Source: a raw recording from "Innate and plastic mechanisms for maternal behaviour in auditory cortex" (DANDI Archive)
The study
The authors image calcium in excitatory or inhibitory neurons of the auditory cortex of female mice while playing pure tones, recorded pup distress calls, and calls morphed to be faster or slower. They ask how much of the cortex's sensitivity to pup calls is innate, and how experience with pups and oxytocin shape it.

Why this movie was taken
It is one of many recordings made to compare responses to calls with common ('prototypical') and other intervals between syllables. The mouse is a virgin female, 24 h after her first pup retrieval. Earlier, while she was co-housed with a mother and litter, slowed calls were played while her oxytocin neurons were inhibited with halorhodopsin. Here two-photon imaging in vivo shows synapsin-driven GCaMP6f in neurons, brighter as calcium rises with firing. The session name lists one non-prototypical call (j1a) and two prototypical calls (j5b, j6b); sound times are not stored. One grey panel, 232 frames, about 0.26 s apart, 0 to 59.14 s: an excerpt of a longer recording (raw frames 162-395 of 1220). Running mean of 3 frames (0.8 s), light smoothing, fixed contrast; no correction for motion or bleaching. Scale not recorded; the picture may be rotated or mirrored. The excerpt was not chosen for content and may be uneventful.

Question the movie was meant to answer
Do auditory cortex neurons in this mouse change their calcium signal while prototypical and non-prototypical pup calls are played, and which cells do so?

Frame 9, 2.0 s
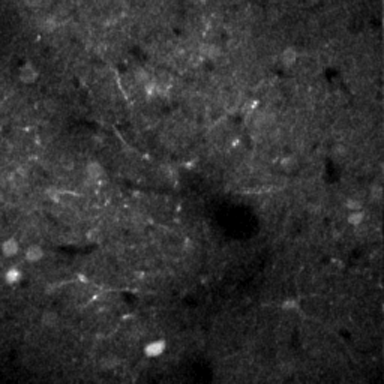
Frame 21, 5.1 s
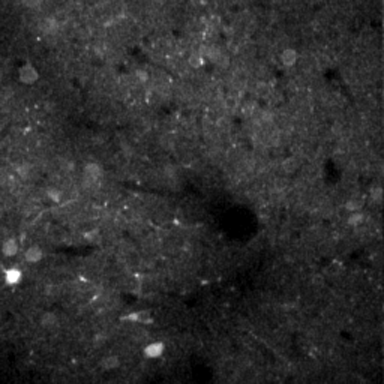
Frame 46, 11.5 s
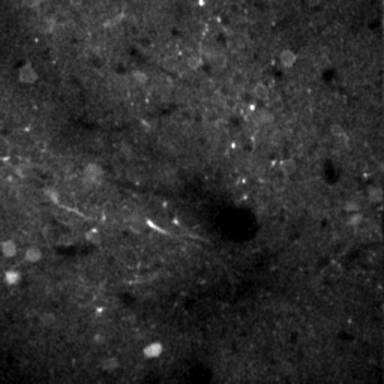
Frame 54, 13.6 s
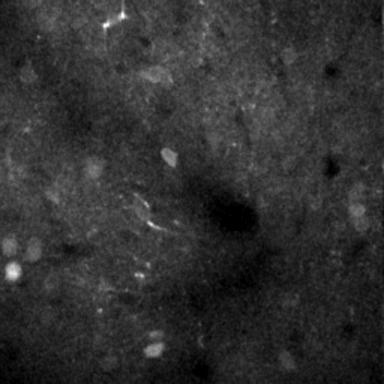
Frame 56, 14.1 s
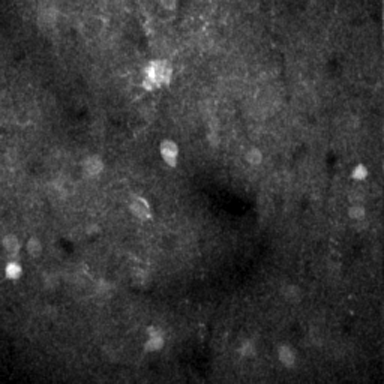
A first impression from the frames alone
The same widely spread set of neurites lights as a unit at 2 s and 44 s. Seen: at about 2.0 s and again at about 43.8 s the same parts appear at the same sites: a long beaded fibre, a second oblique fibre, a forked profile just above the void, a short segment beside the void, and two puncta beyond it. They are mostly absent in the sheets between. The notes describe each event but do not link them. Inference: the converging geometry and common timing suit branches of one mostly out-of-plane neuron or axon, whose arbor is revealed only when it fires; a set of fibres sharing an input is the alternative. Resting somata and vessels look alike at both times, so a common slice alone is a weak explanation, although the first event follows blurred opening frames.

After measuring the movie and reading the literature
Scattered fibres mostly belong to one nerve cell
Eleven separate-looking bright fibre pieces that flash together twice in this mouse's auditory cortex are most likely branches of a single nerve cell, whose body, just out of focus here, is seen joined to two of them in another recording of the same spot.

The limits come first. No depth stack exists, so most of these fibres are linked by timing, not by tracing. The test of whether the cell body brightens with them passes only weakly, in 2 of 3 movies, because its brightness also depends on focus. The source paper could not be opened.

The first reader saw scattered fibres around a dark void light up together at about 2 and 44 s, and proposed branches of one out-of-plane neuron. The fibres are confirmed; the two distant puncta are not. Pixels bright in both events form a radiating arbor that converges at the edge of the void. Of 20 segments found, I kept 11, after seeing their traces. All 11 rise in both events and none exceeds z 3.6 elsewhere in the main movie. Their median correlation is 0.83, against about zero for displaced masks. The puncta follow each other and fire four other times without the fibres.

Two other recordings of the same field provide a held-out test. They contain four more events, in which 11, 11, 10 and 7 of the 11 segments pass z 5; a recording from another mouse shows nothing similar. In rec_15981216, with the plane slightly shifted, a cell body appears at the convergence point and is visibly continuous with two of the segments, the second oblique fibre and the forked process.

Some measurements go against a perfectly unified arbor. Segments 5 and 47 fire alone in rec_15981212, segment 32 in rec_15981216, and segments 25 and 26 share a small event mostly without the rest. Correlation falls to 0.69 in rec_15981216, with one pair at 0.16. Overlapping neurites and focus changes are likely reasons, but weak or branch-limited events are possible.

Processing is unlikely to have produced the pattern. The 3-frame average lengthens events and blurs order, yet the puncta, averaged equally, separate. Display gamma makes the amplitudes nonlinear. It is a thin optical section rather than a projection, which is why branches look disconnected. The excerpts are 59 s of about five minutes, so the event rate and longer-term independence remain unknown.

What is seen is co-firing in one cell's field of one mouse and two branches joined to a soma. That the other nine segments belong, that they are dendrites, and that spikes cause the rises are inferences; a role for pup calls is untestable, as sound times are missing. Grouping disconnected pieces of one neuron by correlation (PMC12121936) and co-active branches of one neuron (PMC6974354) are established. The finding is real, ordinary and useful mainly as a warning against counting one cell many times.

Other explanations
(a) Several neurons or axons sharing an input. For: nine of eleven segments lack traced continuity; segments 5, 32 and 47 have solo events; other neurites are active near the events. Against: co-firing in 6 of 6 events, two branches joined to a soma, nearby puncta that desynchronise. About 0.03 for the core; about 0.15-0.2 that one or more outlying segments (5, 47, 33, 43) belong elsewhere.

(b) Depth or motion artefact. For: event 1 follows blurred frames, the focus moves in all these movies, and the depth control has limited power. Against: small shifts, dark fibres at matched frames, calcium-like decay, and the jump at 14 s not showing the arbor. About 0.01.

(c) Axonal arbor of one remote cell. For: some beading. Against: thick branches leave a visible soma. About 0.01.

(d) Glial cell. For: position beside a possible vessel. Against: synapsin promoter, long thin branches, events of a few seconds. About 0.01.

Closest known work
Nearest opened: PMC12121936 (passages read). Same: one neuron appears as disconnected, far-apart ROIs, grouped by correlation and checked across two environments (r>0.7), much as I checked across recordings. Differs: CA1 axons; no soma named as the check in the passages read. What is left as new: only this one example cell.

PMC6974354 (passages read): awake V1 layer 5 neurons, apical tuft branches of one neuron co-active (mean r=0.92) and coupled to trunk and soma. Differs: V1, sparse labelling, known cells.

PMC6664352 (passages read): review; dendritic calcium reflects backpropagating spikes, with considerable somatic correlation in basal dendrites. Differs: review.

PMC9233502 (search abstract only, not opened): tuft and basal dendrites of layer 2/3 neurons in mouse auditory cortex. Differs: fear conditioning.

Hill et al. 2013 PNAS: title seen in a reference list only; not opened.

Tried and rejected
Withdrawn from my first draft: 'all segments fire together in 6 of 6 events with almost no solo events'. The counts are 11/11 in four events, 10/11 and 7/11 in two, with solo events in three core segments. Tried: recurring slice, not supported. The bright cell shown by the depth jump (about x 170, y 150) was rejected as parent because the branches converge about 20 px lower on another soma. The two puncta were rejected as members. A wave along branches: lags show no consistent order, and 3-frame averaging at about 3.9 Hz cannot resolve one. Soma timing as an independent proof: only weakly passed, in 2 of 3 movies.

